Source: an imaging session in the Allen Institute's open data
# A motor cortex neuron that came to fire after its reward

A mouse was given water for activating one neuron in its motor cortex. For seven minutes it mostly failed. Then the neuron's large bursts became three times as frequent, and the mouse earned 33 rewards in a row. It looks like a brain discovering how to use a cell.

The timing says something stranger. Of the 54 large bursts during that winning streak, 48 came after the water had been delivered, when they postponed the next trial. The rewards were earned mainly by a quieter change: the neuron's resting brightness crept up until it sat on the threshold. Around this cell, the local circuit was occupied above all with licking. And one neighbour, which had no control over the spout, fell silent for five minutes and then abruptly came back.

## The circuit and the task

Layer 2/3 of motor cortex is a sheet of interconnected, mostly excitatory neurons. It combines input from sensory cortex, thalamus and other frontal areas and passes the result to the deeper cells that command movement. A brain-computer interface tests how flexible this sheet is, because the experimenter decides which cell matters and the animal must find it through reward.

The mouse was a female of nearly ten months whose excitatory neurons carried jGCaMP8s, a protein that brightens when firing lets calcium in. A two-photon microscope followed 36 hand-picked cells in primary motor cortex, 125 micrometres deep, near the top of layer 2/3. One was the conditioned neuron. At the start of each trial a water spout withdrew and a tone sounded. Whenever the neuron's brightness exceeded a fixed threshold, the spout stepped closer, faster the brighter the cell, with a delay of about half a second. If it travelled 6 millimetres within 10 seconds, a lick released water. After a reward, the next trial could begin only once the neuron had dropped below threshold again.

In a study of this task, mice improved within 40 trials, the conditioned neuron changed more than most of its neighbours, and brief bursts just before reward did most of the work of moving the spout (Daie and colleagues, 2026, bioRxiv preprint).

This session had 77 trials over 19 minutes, after a few aborted start-up runs with the same neuron. The mouse was rewarded on 13 of the first 36 trials, called the early period here, and then on all of trials 37 to 69, the streak. In the last eight trials the spout arrived five times and the mouse collected three rewards. All measurements below come from this one session, and the mechanisms offered for them are interpretations.

## 1. A raised resting level carried the streak

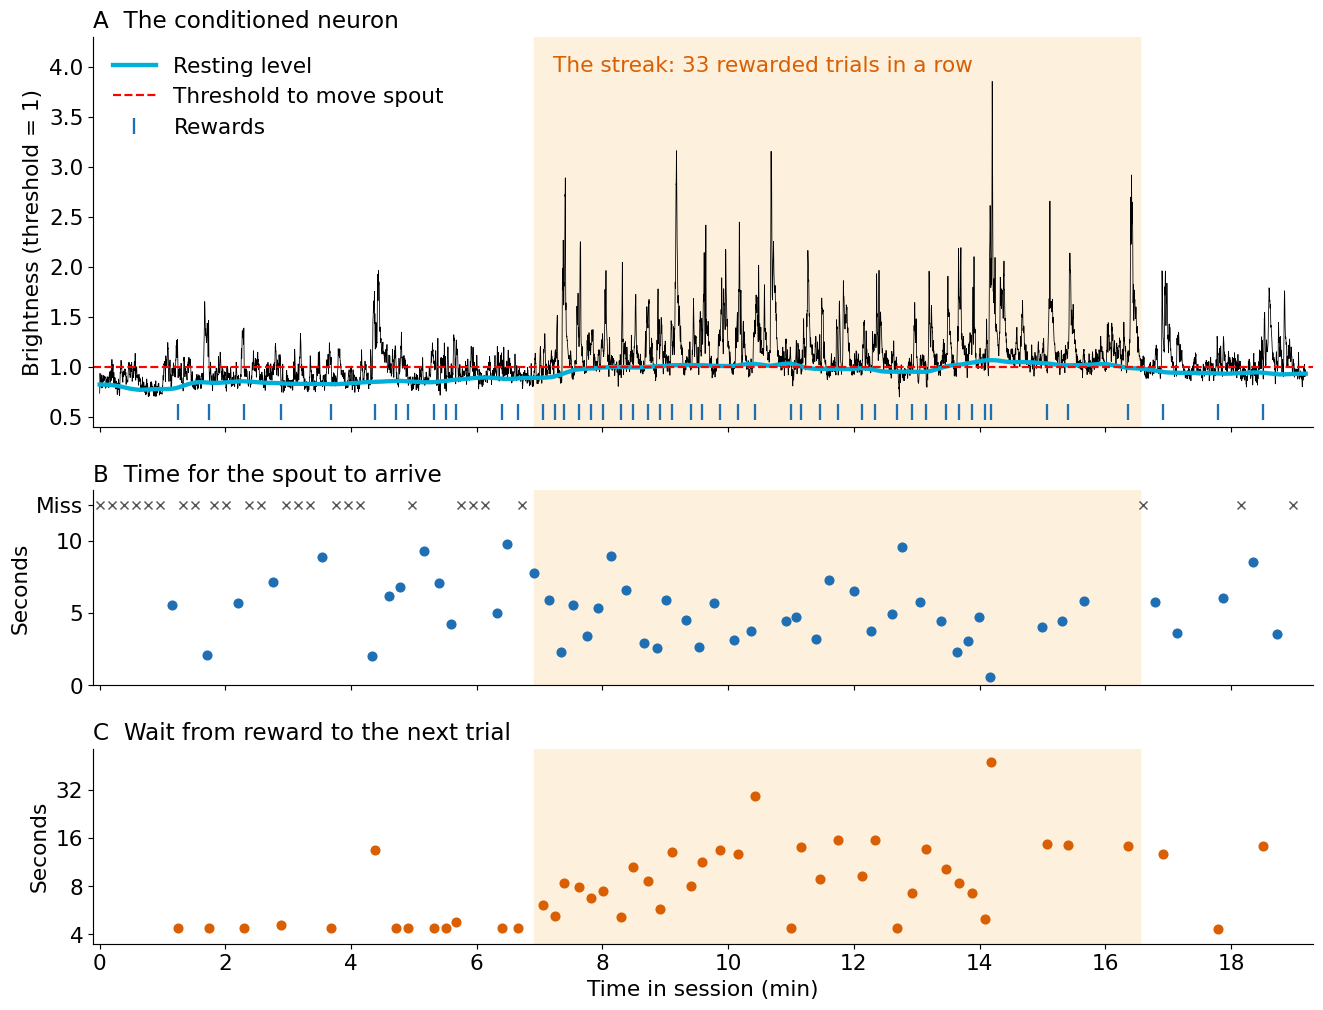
The conditioned neuron's resting level, meaning the level it exceeded four-fifths of the time in the surrounding minute, stood at 85% of threshold in the early period. During the streak it stood at 101%, a rise of 19%. The cell now spent 70% of trial time above threshold, compared with 28% before, so small fluctuations were enough to move the spout. On successful trials the median travel time fell from 6.2 to 4.5 seconds.

What the neuron did on top of that level during trials hardly changed. It averaged 12% above rest in early trials and 11% above rest in the streak. Large bursts, those reaching at least 50% above rest, occurred 2.1 times per minute of trial time early and 2.3 times in the streak.

The higher level is enough to explain most of the success. Had it been added to the neuron's activity on the 23 early misses, an estimated 22 would have become hits. The tails of bursts could inflate this figure, but even the smaller rise seen in the quiet moment before each trial, 12%, would have rescued 16. The neuron's rise at trial start did grow, from 4% to 8% of its resting level. That could be learned timing, or just a rebound from the dip required after each reward.

Why did the level rise? The whole field did not brighten, since the other cells gained a median of 3%. Sideways displacement of the brain is also unlikely, because the rise remained when moments of similar displacement were compared. A higher steady firing rate would fit, perhaps from greater excitability or a sustained input. That would solve the task, which never requires precise timing. The level rose as the bursts multiplied and sank to 94% of threshold as they thinned out at the end, so the two may share a cause, or bursting may leave a slow afterglow.

But the change was not unique to this neuron. Two others rose further, by 20% and 34%. A slow shift in focal depth could also brighten a few cells and spare the rest, and movement along that axis, unmeasured here, is a known source of false signals (Ryan and colleagues, 2020, Journal of Physiology). The recording shows that the raised level moved the spout. It cannot show that the mouse learned to raise it.

## 2. The extra bursts came after the water

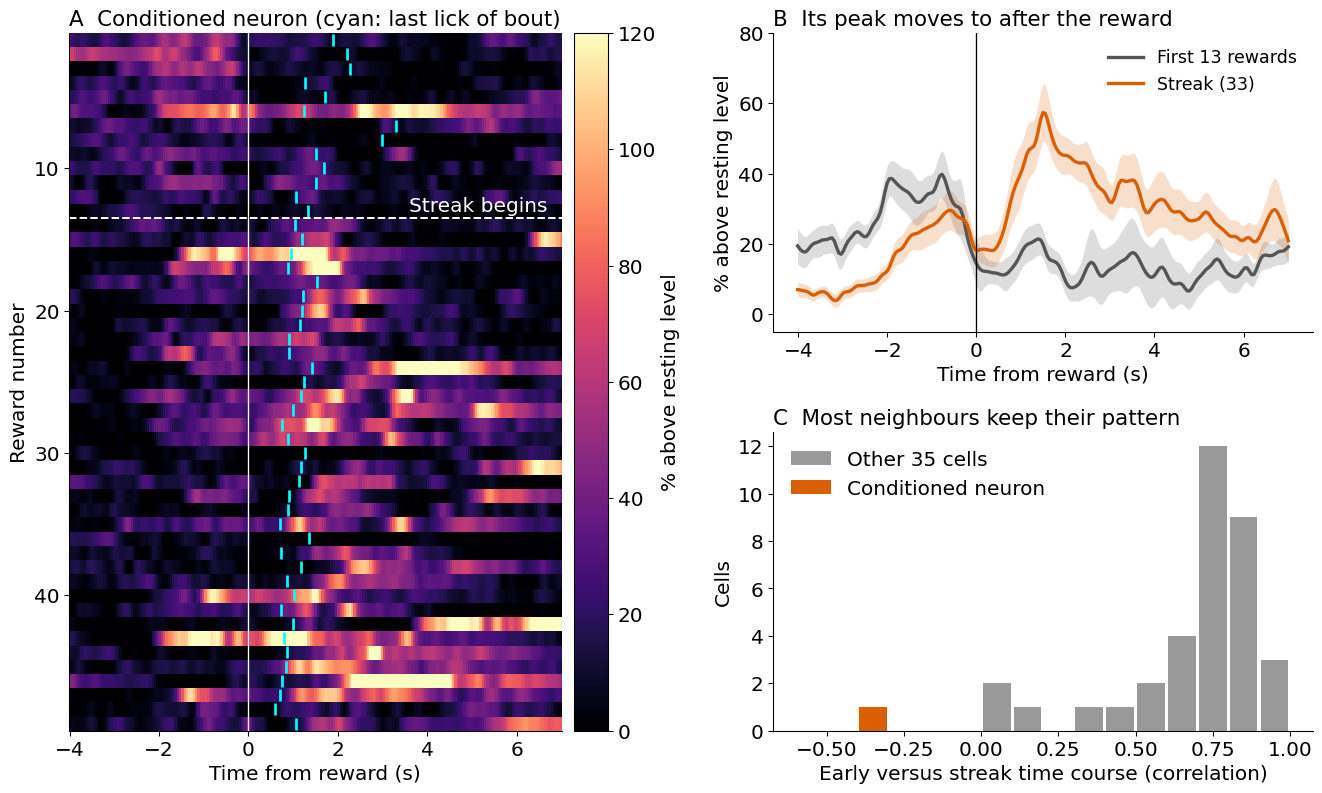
On the 13 early rewards, the conditioned neuron was active before the spout arrived and usually fell quiet during drinking. Its peak in the four seconds before reward had a median height of 50% above rest, against 30% in an equal period afterwards. In the streak the order reversed, to 37% before and 104% after. The later peak was the larger on 30 of 33 streak trials, compared with 3 of 13 early ones. In the intervals between reward and the next trial, large bursts rose from 1.8 per minute, just two events, to 7.7.

These were fresh events. On average the signal dipped as licking began and then climbed again, so it was not simply calcium left over from moving the spout. On the 28 streak trials with a sharp rise, that rise began a median of 1.2 seconds after the first lick and about 0.3 seconds after the last lick of the bout. Brain movement is a poor explanation. Licking displaced the tissue sideways by 2 to 3 micrometres in both periods, yet the bursts were common only in the second.

The mouse's drinking changed at the same time. Bouts shortened from a median of 12 licks over 1.7 seconds to 9 licks over 1.0 second. Shorter bouts were followed by more activity in the neuron, with a rank correlation of −0.61, or −0.44 after allowing for the trend across the session. However, the start of the burst followed the end of licking only loosely from trial to trial, so it is not a precise stop signal.

Bursting itself was not new and did not need water. In three unrewarded minutes of the start-up runs the neuron gave about a dozen large bursts, each within seconds of a rise in the cell most tied to licking. One guess is therefore that the neuron belongs to a movement, such as swallowing, grooming or shifting a paw, which increasingly followed drinking as thirst eased. Another is that reward strengthened the cell's inputs without regard to timing, so that an input arriving after drinking became able to drive it. Without video the two cannot be separated.

## 3. The neuron's activity cost the mouse time

Because each new trial waited for the neuron to fall below threshold, activity after reward was penalised. The median wait from reward to the next tone was 4.4 seconds in the early period, essentially the minimum the apparatus allowed. In the streak it was 9.0 seconds, and once 48 seconds. More activity after a reward meant a longer wait, with a rank correlation of 0.62 within the streak. The speed of the following trial was unrelated to it (0.02).

Waiting took up 65% of the streak. The mouse earned 3.4 rewards per minute, against 1.9 in the whole early period and 2.5 in its second half. With minimal waits, the same trials would have paid 5.7 per minute.

Daie and colleagues also found that waits lengthened with learning, by 1.15 seconds on average, and attributed the activity after reward to lingering activity from the trial. Here the delay grew by more than four seconds and involved separate bursts, though mostly beyond the first 40 trials that they examined. The raised resting level must have contributed too, since a cell resting on the threshold both moves the spout easily and struggles to drop below it. The circuit did not correct this in ten minutes. A plausible reason is that the moving spout gives prompt feedback, whereas nothing tells the mouse why it is waiting.

## 4. Most neighbours kept their pattern

The conditioned neuron was the only one of the 36 whose time course around reward reversed. Its early and streak averages correlated at −0.40, while the median for the other cells was 0.76. The task itself supplies part of this contrast, because early rewards could occur only when this cell had just been active. It does not supply the growth after reward, which was the largest in the sample: 27 percentage points of resting brightness, against a median of 2.

The population's account of the trial stayed readable throughout. Patterns taken from the other 35 cells on early rewards distinguished the spout's approach, drinking and the aftermath with 81% accuracy on streak trials, where chance is 33%.

The conditioned neuron did have company. One lick-related cell gained almost as much after reward, 25 points, and another cell gained 15. These two were also its closest partners from moment to moment, with correlations near 0.3, compared with 0.07 for a typical pair. This suggests a small group sharing a growing input, perhaps from one movement, within a mostly stable network. It agrees with the sparse change reported for this task.

## 5. Licking excited a few cells and was followed by a broad lull

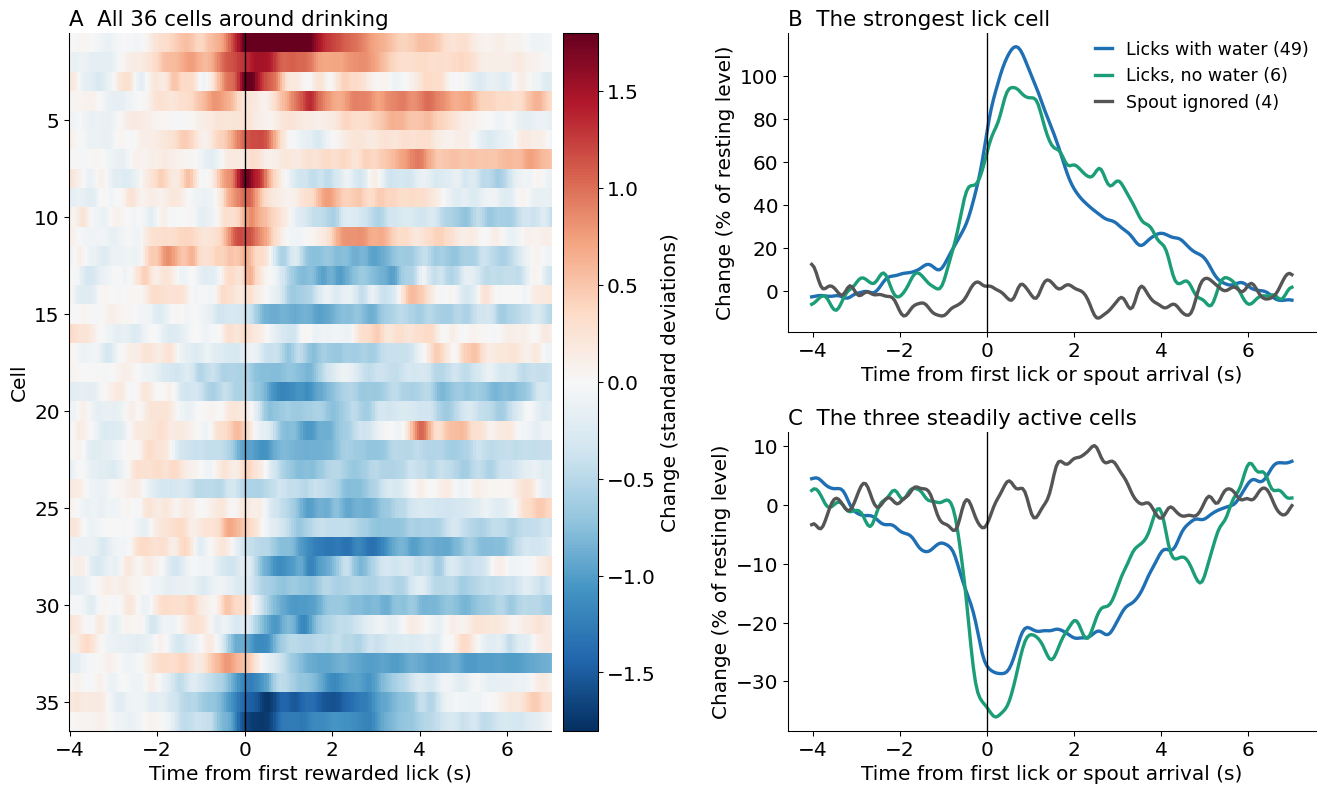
The start of a trial recruited a minority of the circuit: 8 of the 36 cells brightened and 3 dimmed. The first lick had a much wider reach, with 13 cells brightening and 12 dimming. From one to four seconds later, only 6 were above their level during the approach and 22 were below it. Each count includes only changes larger than chance.

The responses had distinct shapes. Three cells gave a single pulse of 14% to 20%, lasting about a second or less and centred on the first contact of the tongue. The strongest lick cell doubled in brightness, peaked 0.7 seconds after contact and rose on all 49 rewards. Three other cells stood out for being continuously active, where most cells fired in isolated bursts. They did the opposite, dimming by 18% to 32%. Their fall was half complete 0.3 to 0.5 seconds before the tongue touched the spout, and it lasted more than three seconds. They include the two whose resting level rose more than the conditioned neuron's.

A change that precedes contact cannot be a response to tasting water. It more likely reflects the command to lick, or the posture that goes with it. A natural mechanism is that the input driving the lick cells also recruits inhibitory neurons, which interrupt the continuously active cells. Inhibitory cells were not identified here, so this is a guess.

The breadth of the lull needs caution. Each cell's signal includes glow from surrounding fibres, and licking moves the brain. Discounting the signal common to all cells reduced the 22 dimmed cells to 18. Discounting sideways movement as well left only 6, though this also removes real activity that accompanies movement. The strongest lick cell, the three brief pulses and the three early dips survived both corrections. The continuously active cells also stayed bright when the brain was similarly displaced without licking, although movement in depth could still contribute to their dips.

Only two cells responded to none of these events, or 12 under the strictest correction. Since the cells were chosen by hand, these fractions probably overstate how much of the layer takes part.

## 6. The strongest lick cell followed the action, with or without water

Late in the session the mouse appeared to lose interest. Its delay between the spout's arrival and the first lick grew from 0.15 seconds in the first half of the streak to 0.6 seconds in the second. Then, on four trials starting with the streak's last, the spout arrived and the mouse ignored it for at least ten seconds.

These trials separate seeing or feeling the spout from acting on it. The strongest lick cell normally rose by 104% of its resting level after arrival. On the ignored arrivals its mean change was zero, and the continuously active cells, taken together, showed no dip. On two of those trials the mouse finally licked about 36 seconds later, and the lick cell then rose by 79% and 120%. The other two timed out under a newly shortened limit.

The converse also occurred. On six occasions long after a reward, the mouse licked without receiving water. The lick cell rose every time, by 51% to 116%, and the continuously active cells dipped about as deeply as they did for a reward. These are few events, but they agree: the most prominent apparent reward signals here do not need water. However, 29% of the lick cell's large transients came with no tongue contact, mostly before the spout had arrived, and may mark licks at the air or another movement. Neurons that encode licking are well established in the tongue and jaw region of motor cortex (Mayrhofer and colleagues, 2019, Neuron), but Daie and colleagues ran this task over the forelimb region. Whether these cells drive the tongue is unknown.

## 7. A bystander fell silent for five minutes and returned

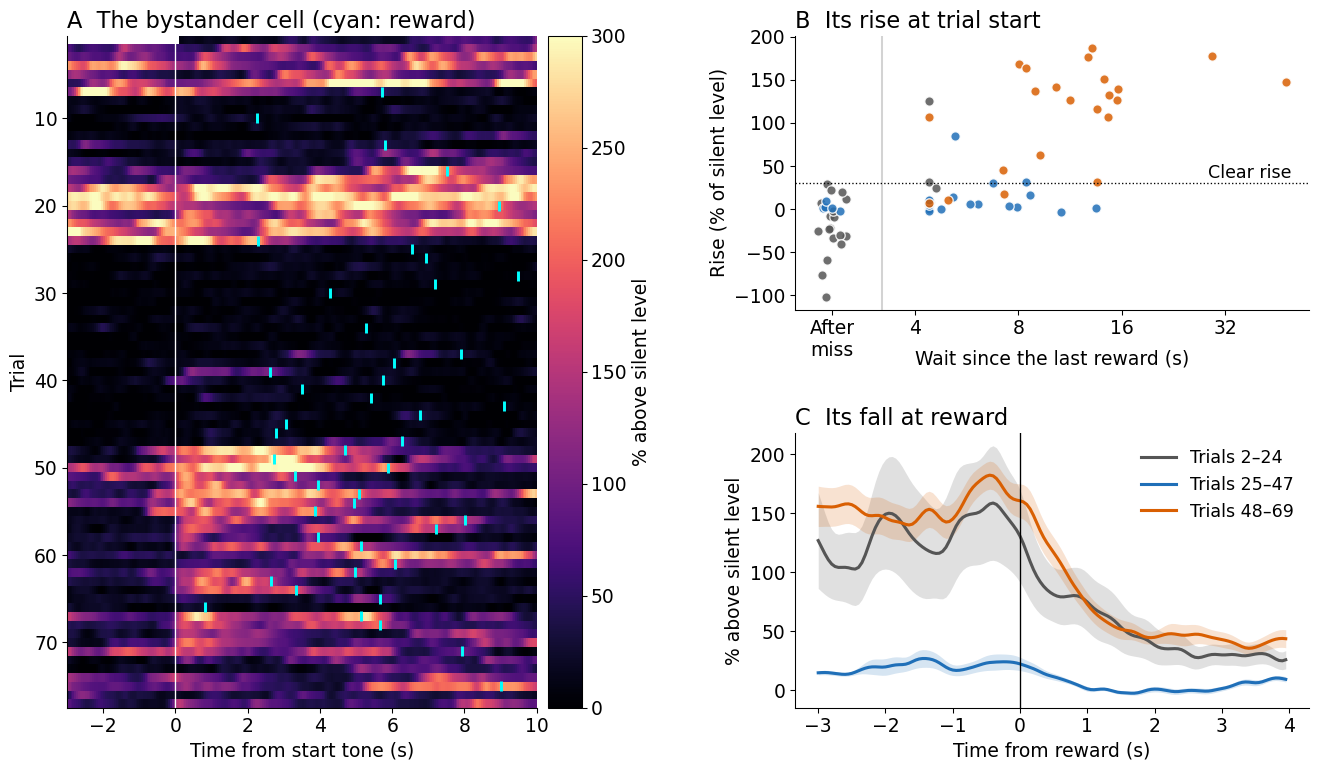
One cell with no influence over the spout changed more abruptly than the conditioned neuron did. During the first 24 trials it fired in long stretches that ran across missed trials and fell at rewards, with a pause of about a minute after the first.

After the reward on trial 24 it went almost silent for five minutes. Its average activity during trials fell from 122% above its silent level to 17%. The mouse began its streak during this silence, so the cell's activity was not needed for success. Loss of focus is an unlikely cause, since the cell still gave an occasional clear transient.

On trial 48 it returned at full strength. It rose clearly, by more than 30% of its silent level, at the start of 19 of the next 22 trials, compared with 2 of 23 before the silence. The rise averaged 110% and began as the spout withdrew, sometimes earlier. The cell typically stayed active while the spout approached and lost about two-thirds of its signal within two seconds of reward. On the two trials where the mouse put off drinking for 36 seconds, it kept firing on and off until the lick. It behaved like a marker of water still to be collected.

This need not be a newly acquired response, because the trials had changed too. Before the silence, 18 of the 23 trials followed a miss, usually with the cell already active, and the rest followed a minimal wait. After its return, the cell rose on all 17 trials that followed a wait of at least eight seconds. After shorter waits it rose on only 2 of 5, just as before the silence. Drinking suppresses this cell, and the conditioned neuron, by stretching the waits, may simply have given its neighbour time to recover.

Waiting does not explain the silence itself, which lasted through consecutive misses and several long waits. So abrupt a loss and return suggests that an existing input was gated off and on, perhaps with a change of posture or strategy.

## What this session adds

In this mouse, three things could each be mistaken for learning to fire on cue. Success followed a slow rise in one cell's resting level. That cell's most conspicuous extra activity came after the reward. The sharpest signal of trial start appeared in a cell that did not control the spout, possibly uncovered by the longer waits. All of this took place against a stable pattern organised around licking.

The mouse sat in a tube, so running was not measured, and neither arousal nor the distances between cells were available. One session cannot show whether reward caused these changes or whether fading thirst would have produced them anyway. It does show that a rising success rate and a more active conditioned neuron, even when they appear together, need not mean that the animal has learned to fire that neuron on cue.

